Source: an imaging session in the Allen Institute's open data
# A visual cortex neuron that disagrees with its sampled inputs

A neuron in the primary visual cortex of one mouse answered gratings drifting along one axis four times as strongly as gratings drifting at right angles to it. The simplest explanation would be that its synapses delivered more excitation for that axis. The 238 input sites watched on its dendrites did not. Their commonest preference was for the axis that the cell answered least, and their pooled glutamate signal leaned the same way.

The inputs also differed with height on the tree. A tenth of a second after a grating appeared, glutamate was rising on the lower dendrites and falling on the upper ones. Some inputs were quietened by gratings, and a few gave their largest signal when the grating went away.

## The cell and the experiment

Excitatory neurons in the upper layers of visual cortex collect thousands of synapses from their neighbours, from layer 4, from the thalamus and from other cortical areas. From this mixture each makes an output that favours certain edge orientations. Earlier imaging of calcium in dendritic spines found that a cell's synapses have diverse preferences, but that their average tends to match the cell's own (Chen and colleagues, Nature, 2013). Spine calcium, however, depends on the receiving cell's voltage as well as on its input. A glutamate sensor reports what the axons deliver, before the cell has weighted it.

This neuron, presumably a layer 2 pyramidal cell, lay in an adult female mouse. It carried a green glutamate sensor, iGluSnFR4f, on its membrane and a red calcium sensor, jRGECO1a, whose signal in the cell body stands in for firing. Two planes were imaged together at roughly 100 frames a second. The lower, about 140 µm deep, grazed the underside of the cell body and crossed six stretches of mainly basal dendrite bearing 116 input sites. The upper, about 100 µm deep, crossed five stretches of ascending dendrite bearing 122. Each site, called an input here, probably represents one synapse or a few. They lay 24 to 200 µm along the dendrites from the cell body, a small sample of a tree with about 4.6 mm of traced cable. Another 33 upper sites lay off this tree, perhaps on other cells, and serve only for comparison.

For an hour the mouse saw gratings drifting in eight directions at two cycles a second, each shown for two seconds with a one-second gap. Every direction and a blank came 130 times. Responses below are changes in fluorescence from the level in the gaps, as a percentage of resting brightness. There was no usable record of running, pupil or eye position.

The inputs were highly visual. Direction mattered to 210 of the 238 (88%, against 2% with directions shuffled). Together they identified the direction on 96% of held-out trials, where chance is 12.5%.

## 1. The pooled input does not predict the cell's preference

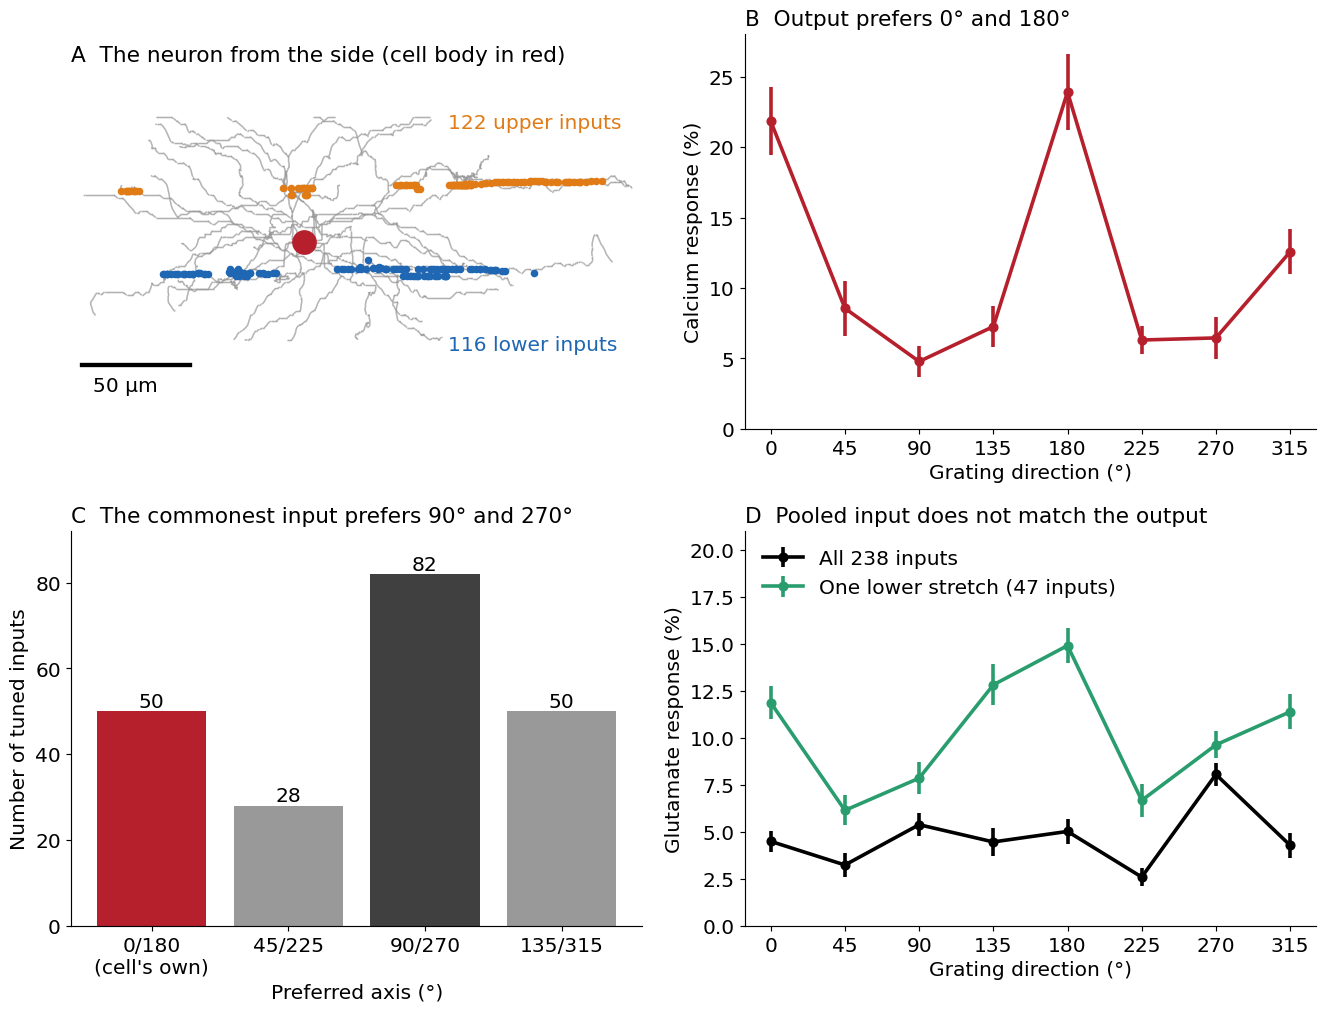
The cell body's signal was strongest during the first 19 minutes, which panels B and D show. Its calcium rose by 23% for motion at 0° or 180° and by 5.6% for motion at 90° or 270°. The first axis won in all 34 rounds of stimuli with complete measurements.

Over the same minutes, glutamate averaged across all inputs rose by 4.8% for the cell's preferred axis and by 6.7% for the perpendicular one. Across the eight directions, input and output were unrelated (correlation −0.05). Over the whole hour the two values were 3.5% and 5.1%. Of the 210 tuned inputs, 82 preferred the perpendicular axis and only 50 shared the cell's. The mismatch remained when bright inputs counted for more, when only excited inputs counted, when only the start of the response counted, and when trials near large brain movements were dropped.

It is less certain that the whole tree leans the wrong way. The single strongest input supplied about a third of the lean, and another sample of branches could plausibly have come out level. Among the 45 tuned inputs with responses above 20%, the two axes were nearly tied, 15 perpendicular to 13 matching. The sites off the tree also favoured the perpendicular axis, so the lean may belong to this patch of cortex. The safe conclusion is that a fourfold preference in the output had no counterpart in the sampled input.

A firing threshold can turn a small advantage into a large one, but these inputs offered no advantage to enlarge. A small one could lie on unobserved branches, or matching synapses may carry more receptors, which a glutamate sensor cannot see. Inhibition, also invisible here, could differ between the axes. Unequal weighting is an attractive guess, because similarly tuned neurons in this layer are known to make the strongest connections with each other (Cossell and colleagues, Nature, 2015).

## 2. One stretch of dendrite agrees with the cell, through three inputs

One lower stretch, with 47 inputs, did favour the cell's axis. It gave 13.4% for that axis and 8.7% for the perpendicular one, and its tuning resembled the output (correlation 0.71). Eight of the other ten stretches leaned the opposite way. Randomly scattering the inputs among the stretches produced so strong an exception, for its size, about 2% of the time.

It is tempting to call this the branch that sets the cell's tuning, but the evidence is against so simple a reading. By head count it was evenly split, with 12 inputs for each axis. Three powerful inputs supplied 85% of its advantage, and they sat on at least two different branches. The stretch's trial-to-trial fluctuations barely tracked the output (correlation 0.12), whereas those of the remaining lower inputs tracked it better (0.37). Other work points the same way: cutting a single basal dendrite from such neurons leaves their preferred orientation unchanged (Park and colleagues, Nature Communications, 2019).

What this stretch does show is how unequal the inputs are. Across the cell, the median input rose by 9% for its best direction, and the strongest by 203%. A tenth of the inputs supplied 48% of the summed increase. Some of this spread must be optical, since synapses differ in focus and in background light. But if much of it is real, a few missed synapses could change a neuron's apparent input tuning.

## 3. Lower dendrites gain glutamate while upper dendrites briefly lose it

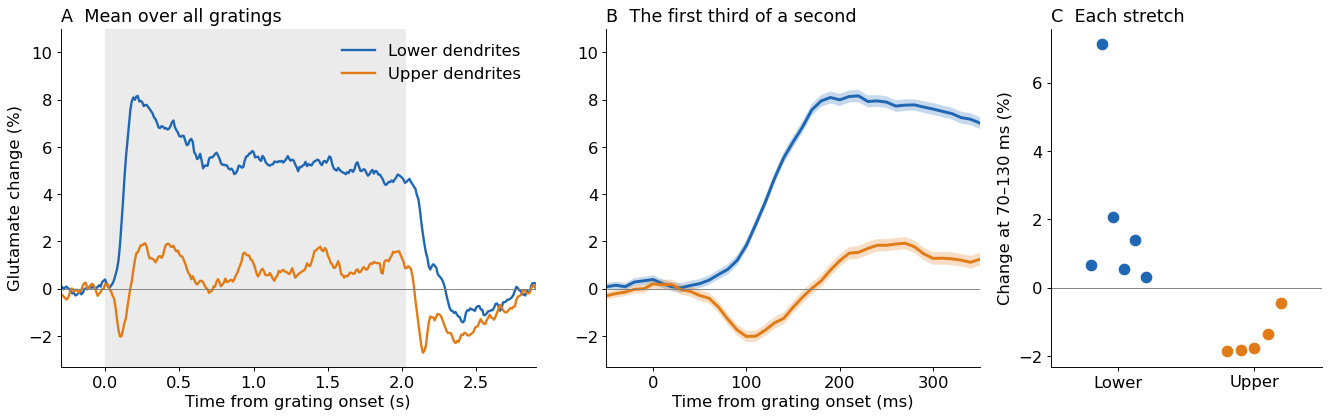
On the lower dendrites, pooled glutamate reached half its peak 124 ms after the grating appeared. It peaked at 8% near 220 ms and settled at about 5%. The cell body's calcium followed, reaching half height at about 180 ms.

On the upper dendrites, glutamate first fell, to 2% below baseline at 100 ms. It recovered by about 170 ms and then hovered only about 1% above baseline. It dipped again roughly 120 ms after the grating ended. Between 70 and 130 ms after onset, all six lower stretches were above baseline and all five upper stretches were below it (p = 0.004).

The dip appeared for seven of the eight directions, was absent on blank trials, and survived the removal of trials near large movements. The two planes used separate light paths, but the dip looked like a pause in release: it took more than 50 ms to develop and mainly removed the largest signals. Distance from the cell body did not explain it either. Among inputs 40 to 120 µm out, the early change was +1.8% below and −1.3% above.

The upper dendrites were not poorly informed. Their inputs alone identified the direction on 85% of trials, against 89% for the lower ones. Their well-driven inputs tended to rise later, reaching half height at about 180 ms against 135 ms. The balance also differed. Gratings excited 71 lower inputs and suppressed 16, but excited 53 upper inputs and suppressed 34. On the upper dendrites, the losses cancelled about two thirds of the gains. This sustained difference may not be general. It was less consistent between stretches than the early one (p = 0.08), one forked stretch supplied 84 of the 122 upper inputs, and the upper sites off the tree sustained nearly 4%.

One possible mechanism is that the lower dendrites receive more of the direct drive ascending from layer 4. The upper ones may receive more from superficial neurons whose ongoing firing is cut by fast inhibition whenever the scene changes. Lower inputs that gratings did not excite also dipped slightly, so the pause may be widespread and simply hidden below by stronger excitation. The axons' origins were not identified, so this remains a guess.

## 4. Inputs pulse with the passing bars, but mostly out of step

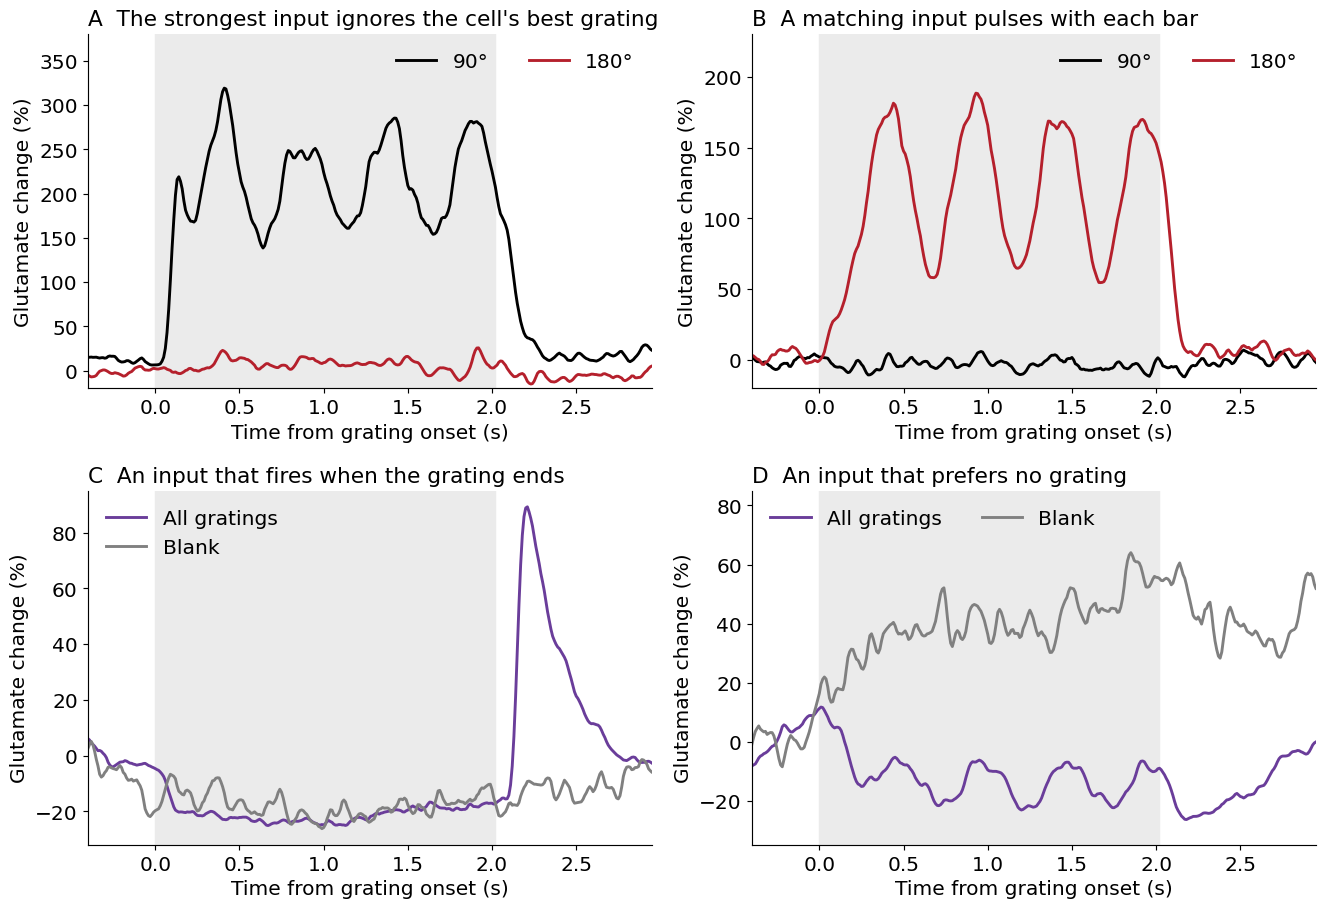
Most inputs, 210 of 238, carried some trace of the grating's two-per-second rhythm. Panels A and B show the two inputs with the largest mean responses. One is almost blind to the cell's best grating. The other answers that grating with four clean pulses, one for each cycle. Among 76 well-driven inputs, the rhythm's amplitude was typically 0.6 times the mean response. It exceeded the mean in about a fifth, the usual mark of a simple cell, which cares exactly where the light and dark bars fall.

Different inputs peaked at different moments, so only about 17% of their rhythmic amplitude survived pooling. Wholly random timing would leave about 10%. Presumably the presynaptic cells look at slightly different places, or prefer opposite contrasts, so that each bar reaches them in turn.

Timing could in principle have solved the puzzle of the cell's preference, if inputs arrived together only for the preferred axis. There was one hint of this: the pooled rhythm on the lower dendrites was largest at 180°. But it was weak at 0°, which drove the cell almost as well. Across the whole sample, the peak of the average glutamate signal was no greater for the preferred directions (4.9% and 6.1%) than for the perpendicular ones (6.7% and 6.4%).

## 5. Some inputs report that the grating has gone

Fifty inputs (21%) released less glutamate during gratings than just before them. Thirty of these also fell below their level on blank trials, which indicates true suppression of ongoing release. In some of the rest, the apparent fall was just the tail of a response to the previous grating's end.

Twenty-three inputs, split evenly between the two planes, rose when gratings ended. Three were striking. The one in panel C stayed low during every grating, then jumped by 109 percentage points, peaking about 170 ms after the grating vanished. It did so after all eight directions and never after the blank, on average. A second, 7 µm along the same upper branch, jumped by 68 points with the same timing. Weaker responses between the two may be partly their spillover. The third, on a lower dendrite, jumped by 97 points in a briefer burst. A rebound from inhibition in the presynaptic cells would produce such signals. So would a response to dimming, since stray light reaching the microscope suggests that the empty screen was darker than the gratings.

The input in panel D behaved differently again. During blanks it averaged 54 percentage points above its level during gratings. Its smooth climb is an average of irregular bursts, and a quarter of the blanks supplied three quarters of the excess. This could look like a signal that an expected grating was missing. However, the climb began before the grating was due, and the input burst once before any grating had been shown. Its axon may come from a cell that bursts spontaneously and is held back by gratings.

## 6. Neighbours are nearly independent, apart from rare pairs and a common swell

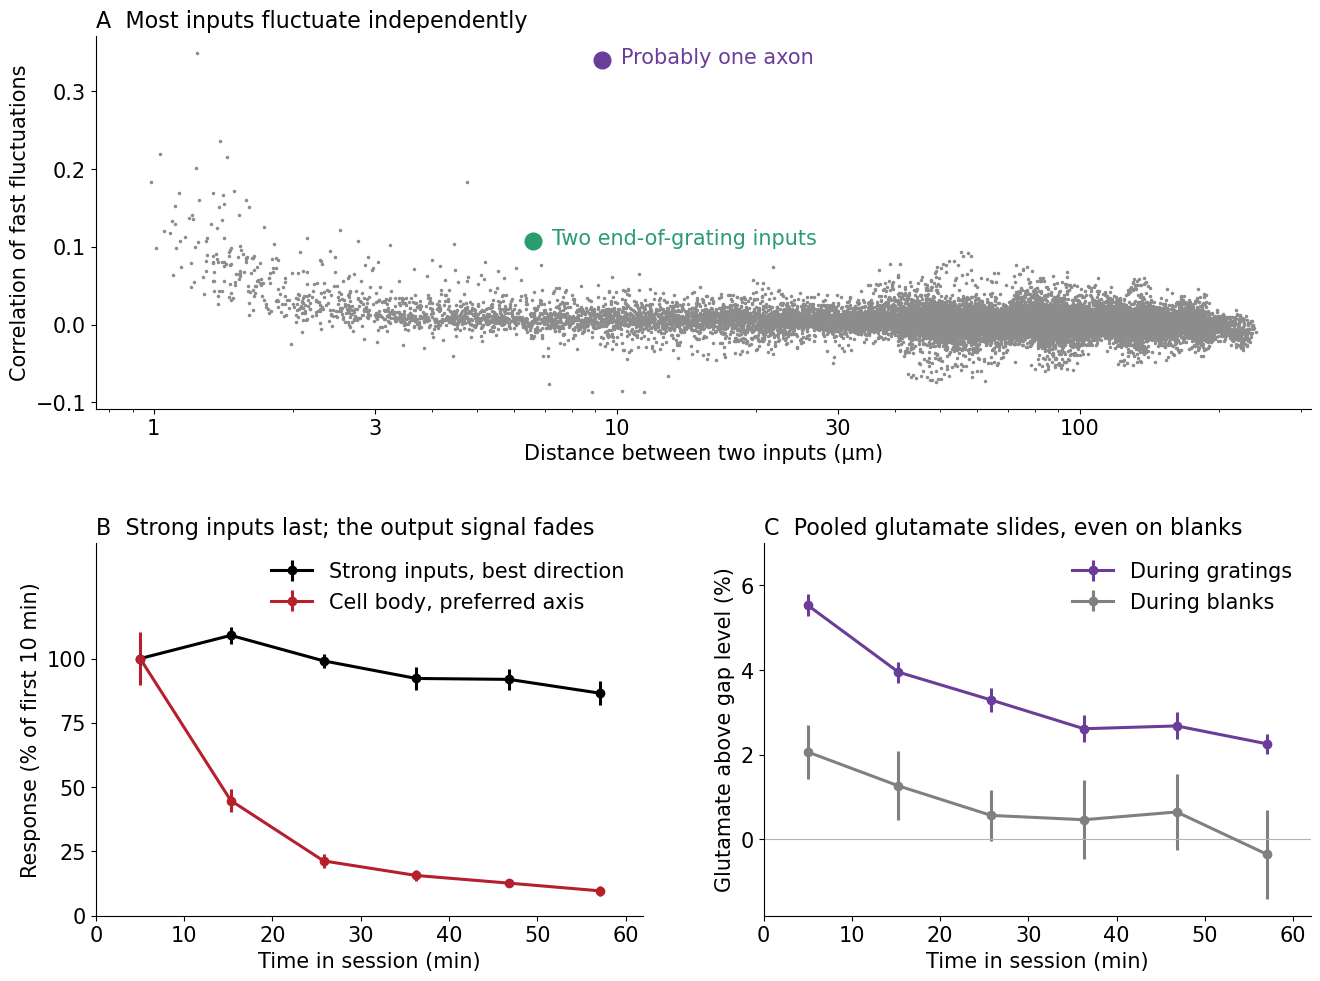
Inputs less than 2 µm apart had similar tuning (correlation 0.36). The similarity fell to 0.12 at 2 to 5 µm. At 5 to 10 µm it was 0.06, no more than for any two inputs on the same stretch. Over such short distances, blurred light or spreading glutamate could account for the likeness, and crosstalk between synapses is a known limit of these sensors (Aggarwal and colleagues, Nature Methods, 2023). This cell showed no convincing larger clusters of like-tuned inputs.

Fast fluctuations, those left once the average visual response is set aside, were almost private to each input. Among 27,306 pairs more than 6 µm apart, the median correlation was 0.003, and only two pairs exceeded 0.1. One, just above that level, was the pair of end-of-grating inputs. The other reached 0.34, peaking with no delay. Its two members were 9 µm apart, shared their tuning (0.87), and were both suppressed by gratings. The sites between them did not join in. Two of the cell's dendrites run side by side there, too close to tell whether the pair shares one. One axon touching the same neuron twice is the most probable explanation, though only anatomy could prove it.

Over seconds, the inputs shared a weak common swell. The average pair's trial-to-trial correlation was just 0.04, but nearly nine in ten inputs moved in the same direction with it. The variance of the pooled signal was therefore roughly ten times what independent inputs would give, and the upper and lower pools rose and fell together (0.65). Glutamate was about 4% higher around bouts of large brain movement, suggesting arousal or locomotion. The shared swell persisted outside those bouts, although smaller movements or blood flow could contribute.

The cell body followed these fluctuations modestly. For a given grating, trials with more lower input gave more calcium (correlation 0.30, against a chance limit of 0.11). Upper input gave 0.20. After allowing for brightness changes common to both colours at the cell body, the values were 0.19 and 0.05. Only the link with the lower dendrites survived, and they shared an imaging plane with the cell body, so some optical contribution remains possible.

## 7. Strong inputs hold steady while the cell body's signal fades

Between the first and last ten minutes, the strong inputs kept nearly nine tenths of their best response (panel B above). Their preferred orientations moved by a median of only 9° between the first and last quarters of the session. The input pattern from the first 19 minutes still identified the direction on 91% of trials in the last 19.

Pooled glutamate slid further. Measured from the gaps between gratings, the lower response fell from 7.5% to 4.4%, and the upper from 3.5% to zero. But the signal on blank trials slid too (panel C). Measured from the blanks, the response of all inputs together went only from 3.5% to 2.6%, a change within the noise. Much of the slide may therefore reflect a change in release during the gaps, and it does not establish habituation to gratings.

The cell body's response to its preferred axis collapsed from 30% to 3%, and about half of that remainder was stray light from the screen. A faint preference for the axis still lasted through the second half hour. The cell may have fired less, but the resting red fluorescence also fell by 29%. This sensor is known to leave a pool of poorly responsive fluorescence inside cells (Dana and colleagues, eLife, 2016), so modest bleaching could hide the loss of most working sensor. And because the plane only grazed the cell body, a few micrometres of focus drift could have dimmed it as much. The session cannot show that the neuron stopped firing.

## What this neuron suggests

This is one cell in one mouse, seen through a small share of its synapses. Within that sample, the dendrites were offered precise, stable information about every direction, along with signals for the end and the absence of a grating. Glutamate rose earlier and further on the lower branches. The cell's own preference could not be read from a count of its inputs, from their summed glutamate or from their pooled timing. It may lie in how strongly particular synapses act on the cell, in inhibition, or in inputs on branches that were out of view.

